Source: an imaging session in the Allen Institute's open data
# A sprinting mouse moves its eye, and visual cortex changes which cells answer

This mouse had a ritual. About every four seconds it sprinted, slowed, stopped to lick a water spout and sprinted again. As many of the sprints began, its eye jumped sideways, nearly always the same way, and then slid or jumped back.

Many responsive excitatory cells in the upper layers of its primary visual cortex were very sensitive to that small movement. One was silent to an image at one eye position and responded strongly to the same image at another. A second did the reverse. Much of what first looked like modulation by running, like teams of cells acting together, or like an unstable code followed from where the eye pointed. Two effects survived once gaze was accounted for. Cells that answer the appearance of an image faded by nearly half over the hour. Cells that answer its disappearance did not fade, but their average response rose and fell threefold around each lick and sprint.

## The circuit and the experiment

Layer 2/3 of primary visual cortex combines input from the thalamus and layer 4 and passes the result to higher visual areas. Each excitatory cell looks at a small patch of the visual field, its receptive field, and fires mainly when a suitable pattern falls there. Inhibitory neurons and neuromodulators adjust how strongly it answers.

The recording is one 75-minute Allen Institute session in a head-fixed male mouse nearly four months old. A two-photon microscope imaged one plane, 175 µm deep, 31 times a second. Excitatory neurons made the calcium indicator GCaMP6f, whose fractional brightening (ΔF/F) stands in for firing. There were 132 outlined sources, called cells here. Only 68 had the size and round shape of a cell body, and many of the rest are probably dendrites. The glow of the surrounding processes, the neuropil, has been subtracted from the ΔF/F values.

For an hour, one of eight natural images flashed for 250 ms every 750 ms, with grey between. The image repeated until it changed, and a lick just after a change earned water. Five percent of repeats were scheduled to be left out. The mouse knew these images from 13 earlier sessions. Afterwards it saw grey for five minutes and then ten showings of a 30-second film.

The mouse caught 111 of 123 changes, but it also guessed constantly, and premature licks, which postponed the change, cut short 675 of 818 trials. An unrewarded lick was followed by a sprint peaking near 50 cm/s and by another lick a median 3.8 s later. Once five to nine flashes had passed, the mouse licked to 40% of unchanged images and 89% of changed ones. It was using both a clock and its eyes.

## A few cells mark each image's arrival, and others its departure

Only 28 cells (21%) clearly answered a repeated image, with a mean rise above 2% ΔF/F, and just ten of those looked like cell bodies. Lowering the bar to 1% roughly doubles the count. Seventeen of the 28 answered just one image. Sparse as it was, the population identified the image on 76% of held-out repeat flashes, where chance is 12.5%.

Twenty were onset cells, which reached half their peak a median 100 ms after the image appeared. Nine were offset cells, which did so about 115 ms after it vanished. Only one belonged to both groups, and for different images. Seven offset cells stayed silent when a flash was omitted, so they need a real disappearance and are not simply keeping time. For these cells the return to grey is probably a stimulus in its own right, either by reversing local contrast or by releasing inhibition.

Below, a response of 1 means a cell's usual response to repeats of the images it prefers.

## Eye position switches cells on and off

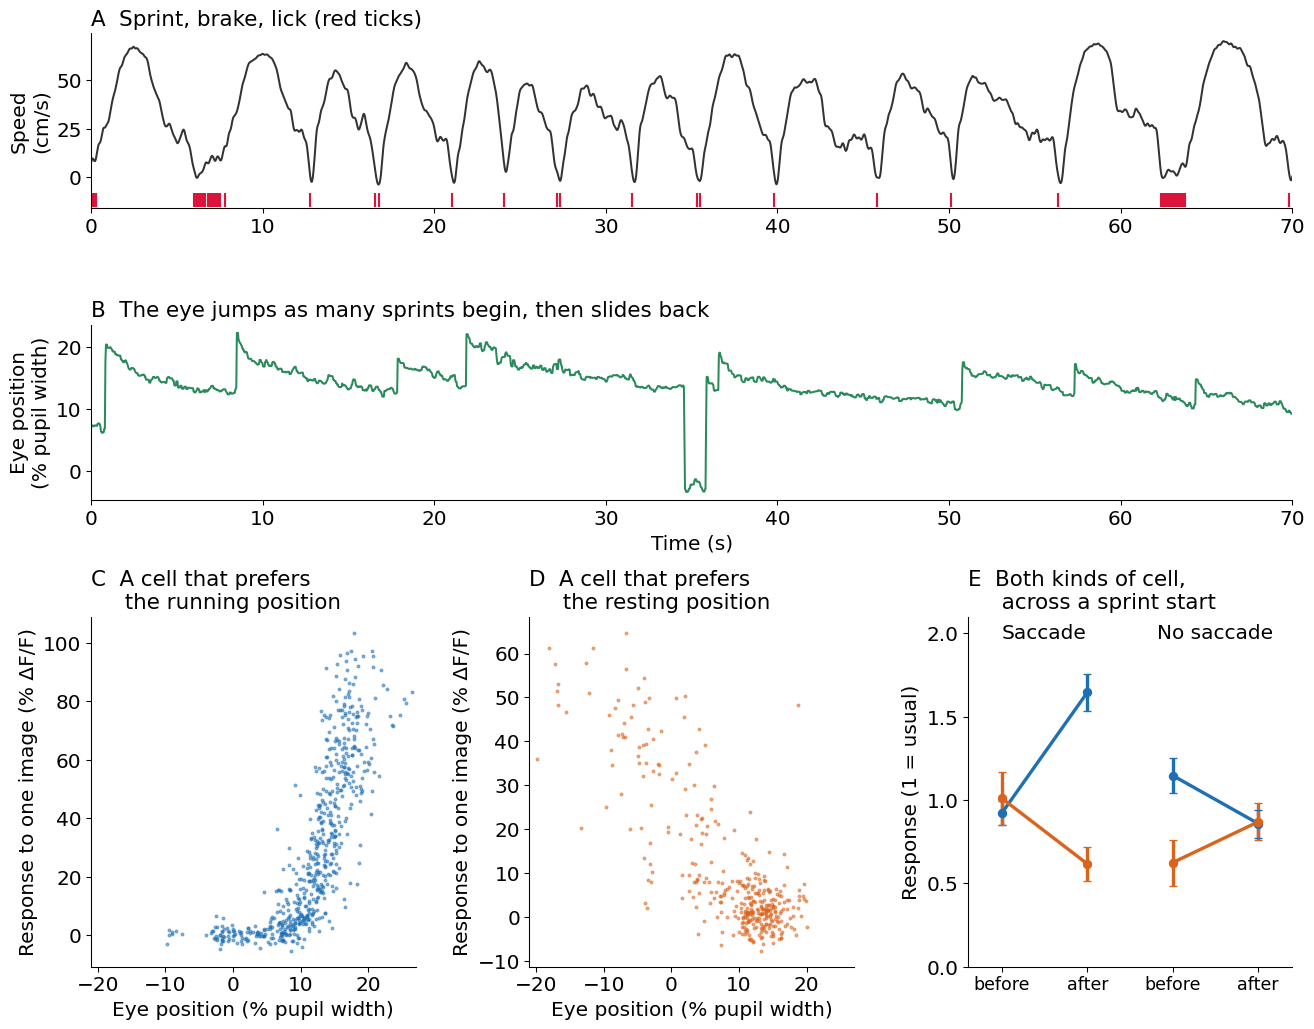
Of 766 horizontal saccades, 481 went in one direction, towards what I will call the running position. Of those, 93% came while the mouse was accelerating, which it did only 31% of the time (panels A and B). The return saccades came mostly during braking. A typical jump moved the pupil by 11% of its own width, probably a few degrees of gaze.

Twelve of the 28 responsive cells grew stronger or weaker with horizontal eye position, even among repeats of one image and with running accounted for. Shifting the eye record in time gave at most three. Between the quarters of flashes at either extreme of gaze, the cell in panel C went from almost nothing to about 60% ΔF/F. The cell in panel D went from 30% to 3%. In the most sensitive cells, gaze predicted about half of the flash-to-flash variance on held-out trials.

Without the eye record many of these would have passed for running cells. Fifteen cells varied with speed, twelve upwards and three downwards. Accounting for gaze cut their dependence on speed by a median of about 60%. Only five of the fifteen kept a clear effect, and all three apparent cases of suppression by running shrank by more than half.

The ritual supplies a natural test, because only about half the sprints began with a saccade (panel E). After one, cells preferring the running position rose from 0.92 to 1.64, while the opposite kind fell from 1.01 to 0.62. Without one, the eye kept sliding back and both trends reversed. Sprints with saccades were also faster, however. The rise survives allowing for that, whereas the fall cannot be separated from speed in this comparison.

Pupil size and sideways brain movement did not explain the gaze effect. In all but one of the twelve cells it also largely vanished for images the cell did not prefer, which argues against a shift in focus.

The probable mechanism is simple. The picture is fixed on the screen, so an eye movement carries an edge or a texture into one receptive field and out of another. Three further cells fit this well, peaking at an intermediate eye position and falling off on both sides. Receptive fields were not mapped here, so this remains an inference. Visual cortex also receives a non-visual saccade signal from the pulvinar nucleus of the thalamus (Miura and Scanziani, Nature, 2022), but a brief signal fits poorly with an effect that follows the eye's position for seconds.

Head-fixed mice are known to make saccades together with attempted head turns (Zahler and colleagues, eLife, 2021). My guess is that this mouse pushed off with a habitual twist. None of this contradicts the well-known boost that running gives visual responses (Niell and Stryker, 2010), since this animal was hardly ever at rest during the task.

## Cells that like the same image can be partners or opposites

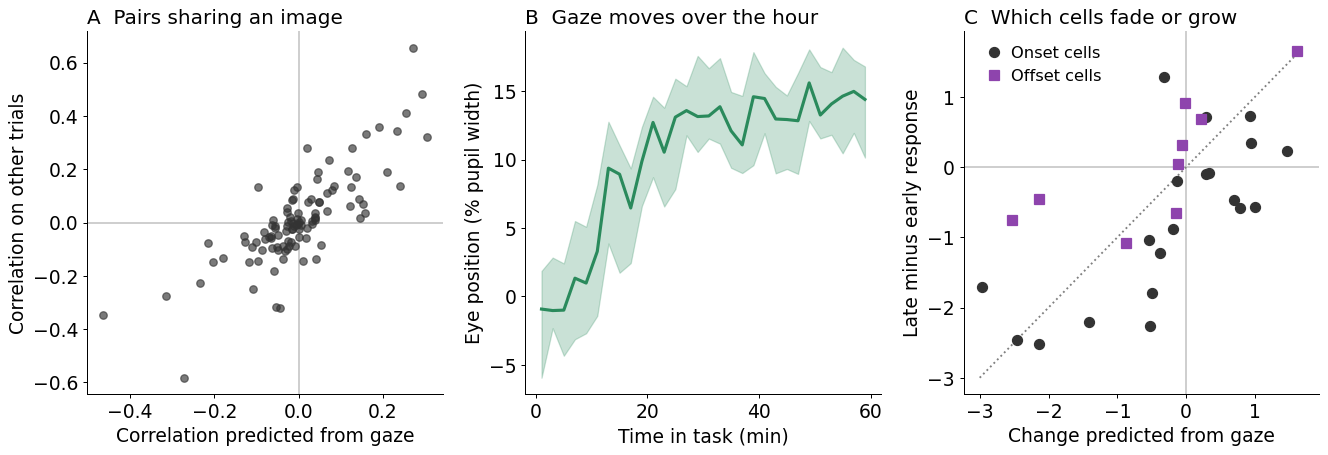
Cells that answered the same image did not form a team. Across 105 such pairings, the correlation of their flash-to-flash fluctuations averaged only 0.02. That average hides a range from −0.54 to +0.74.

Gaze predicted where a pair fell in that range. The two cells' separate dependences on eye position, measured on one set of trials, predicted their correlation on the other trials well (r = 0.80, panel A). Eighteen pairings that favoured the same eye position correlated at +0.25 on average. Eighteen that favoured opposite positions correlated at −0.13. Removing the effect of gaze left +0.13 and about zero. Removing speed, acceleration and pupil size instead did much less, leaving +0.21 and −0.09.

The negative correlations therefore need no mutual inhibition. The cells probably take turns because the eye offers the image first to one and then to the other. About half of the positive correlation remains, and one pair some 100 µm apart still correlated at 0.47. Such pairs may share input or be connected, though two branches of one neuron would look the same.

## Over the hour, gaze reshuffles the cells while onset responses fade

Between the first and last 20 minutes, mean speed rose from 19 to 32 cm/s. The eye moved towards the running position by a tenth of the pupil's width, mostly early on (panel B above). Meanwhile eight cells steadily weakened and four strengthened. One lost virtually its whole response, and another gained one from nothing.

A cell's sensitivity to gaze over seconds predicted its fate over the hour (rank correlation 0.71; panel C, in units of the usual response). Changes in its resting brightness did not. A good part of this apparent drift therefore requires no change in the circuit.

Something else did change. At matched eye positions, 19 of the 20 onset cells answered less late than early, and the group fell from 1.36 to 0.73. Longer strings of repeats late in the hour explain only a little of this. The neuropil's response to flashes also fell, by about a third. Offset cells did not share the decline. They went from 0.75 to 1.03, a rise that was not statistically reliable.

Drowsiness is an unlikely cause. The pupil widened by 11%, and the mouse missed only one of the last 34 changes. Bleaching should have affected offset cells too. My guess is slow habituation of the pathway that signals image onset. A cost of very high arousal is also possible, as is a change of focal depth, since the tissue crept about 12 µm sideways.

The population still identified 80% of images early and 73% late. But its code had shifted, for a readout fixed in the first 20 minutes identified only about 58% in the last 20.

## Offset cells follow the push-off

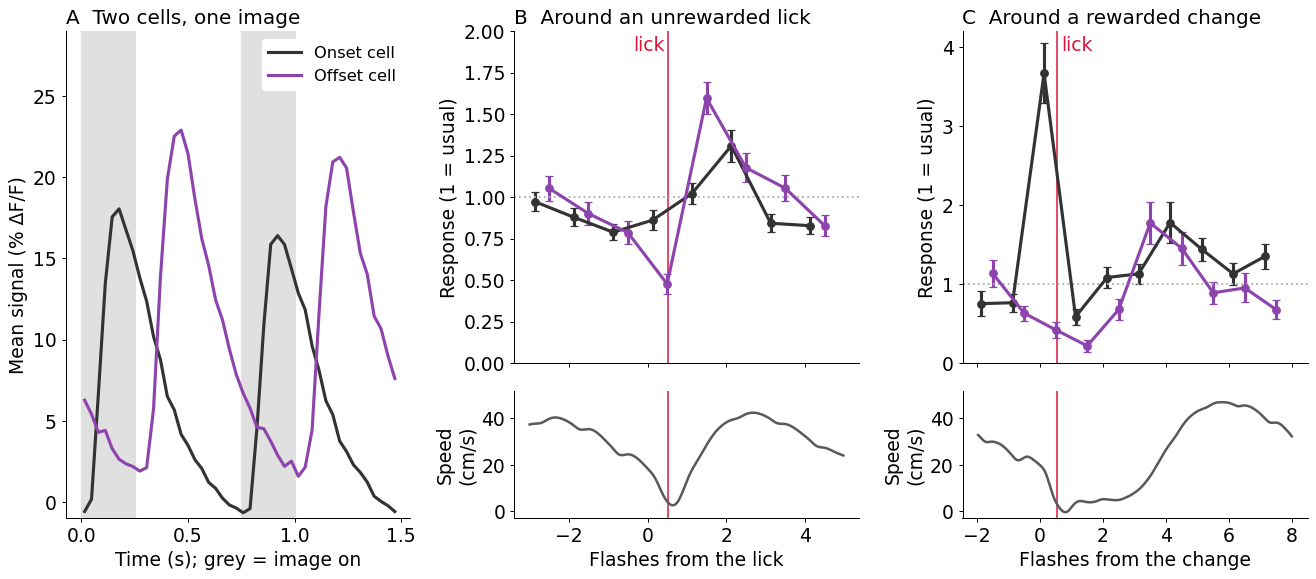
Onset and offset cells divide each flash cycle between them (panel A, where shading marks the image), and the ritual treated them differently. Across 529 unrewarded licks, the offset response sank to 0.48 on the flash when the mouse stopped and licked. One flash later, as it pushed off, the response reached 1.60 (panel B). Four of the nine cells were nearly silenced at the lick and two hardly dipped, but all nine answered more at push-off than at the lick. Onset cells swung much less.

The phase of the sprint mattered more than its speed. At similar speeds, between 15 and 45 cm/s, offset cells gave 1.41 during acceleration and 0.71 during braking. The swing persisted in sprints without a saccade, from 0.39 to 1.42. An effect of acceleration also remained after allowing for gaze, pupil size, licking and measured brain movement together. The weaker effect in onset cells did not pass that test.

The brain did shift slightly at each lick. Yet the signal in quiet cells varied by less than 1% ΔF/F, and most offset cells showed little of the swing during images they did not prefer. Their visual response was being scaled.

Large offset responses were followed about 0.4 s later by a slightly wider pupil. In other work, noradrenergic axons in cortex are most active around the start of walking and during rapid dilation, while cholinergic activity lasts throughout the walk (Reimer and colleagues, Nature Communications, 2016). A pulse of noradrenaline at each push-off is therefore a reasonable guess. But the offset response falls at the very moment of the lick, so suppression during the stop followed by a rebound would fit too.

## A real change makes a burst, and a guess does not

Onset cells answered a changed image with a median 2.3 times their usual response. A few very large responses lift the mean in panel C above that. About six otherwise quiet cells joined in. Firing inferred from calcium transients, a measure that misses small events and exaggerates contrasts, rose fivefold across all cells in the first quarter second. Seven of the nine offset cells gave no boost, but their turn came just as the mouse licked, when they were weak anyway.

On the next flash, with the mouse stopped and drinking, onset cells gave about half their usual response, and inferred firing fell to 11% of normal. After the 12 missed changes, mostly to weak images, inferred firing was also low but fluorescence showed no dip, so drinking may matter as much as adaptation. Onset responses rebounded to about 1.4 as running resumed, then sank to 0.84 after more than 30 repeats.

A large first response followed by weaker ones fits depressing synapses, which have been proposed as the short-term memory for this task (Hu and colleagues, PLoS Computational Biology, 2021). One offset cell did the opposite. Its response grew over tens of seconds in each of five long runs of its image, usually more than doubling. Such sensitizing cells are known in this cortex and have been linked to somatostatin interneurons (Heintz and colleagues, Nature Communications, 2022).

Omissions drove a slow ramp in only three cells. On the next flash, onset cells gave a median 1.4 times their usual response, as expected if they had partly recovered. When a lick was due, the mouse licked to 76% of those flashes.

Ordinary false licks had no comparable signal. They came 0.40 s after the flash, exactly as correct licks did, yet the population's early fluorescence response was about a third of that on caught changes, and its inferred firing a seventh. Onset cells answered only marginally more before a false lick than when the mouse held back. Elapsed time, running and pupil size predicted false licks fairly well, scoring 0.77 on a scale where 0.5 is chance and 1 is perfect. Adding the onset cells made it 0.78. The mouse was already slowing more than a second beforehand. Most guesses probably arise elsewhere, with the flash serving only as a starting signal.

Missed changes drew about half the fluorescence response that caught ones did, but that is weak evidence that these cells guide the choice. Ten of the 12 misses involved two images that drove this patch poorly. Two other images drove it just as poorly and were missed once in 29 changes.

## Cells that ignored the task answer the film like clockwork

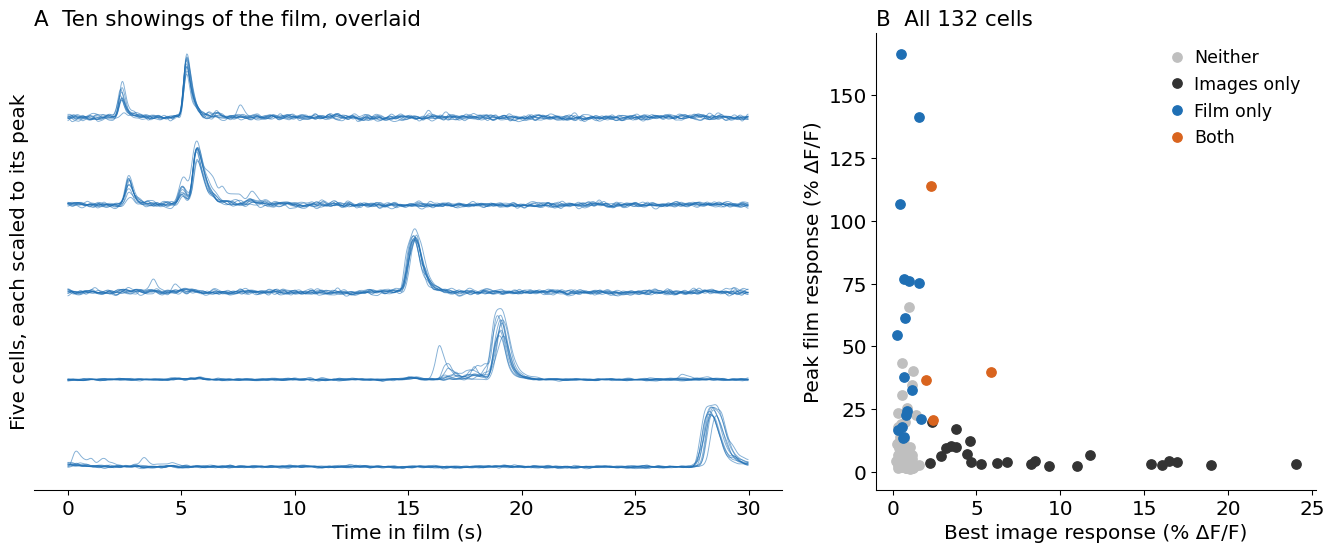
The film drove 21 cells reliably, and 17 of them had not clearly answered repeats of any task image. The overlap of four is what chance predicts. Six cells repeated their time course with correlations above 0.9 between showings, each with a main burst lasting under a second (panel A shows five). The strongest averaged 166% ΔF/F at its peak, yet had given only 0.5% to its best task image (panel B).

The mouse also tended to brake at the same points in each showing, so some film responses could reflect movement. The most reliable cells argue against that. One gave bursts of 100–122% on all ten showings, whether the mouse was standing still or running at 51 cm/s.

The silence of these cells during the task probably reflects narrow selectivity, although the film came last and the mouse ran faster during it. It need not mean that familiarity had suppressed them, because 900 moving frames offer far more chances to match a receptive field than eight stills.

## What this patch of cortex does

These cells behave as detectors of specific patterns at specific places on the retina. Their selectivity is probably the common cause of the silent majority, the precise film responses and the large effect of a small eye movement. Recent stimulation then scales the onset cells, while the phase of the animal's movement scales the offset cells.

The evidence comes from one plane in one mouse with an unusual habit, and most of it rests on 28 cells. It does show that which cells answered a familiar image depended on gaze, and that the mouse kept detecting changes while its own eye movements turned some of them on and others off.

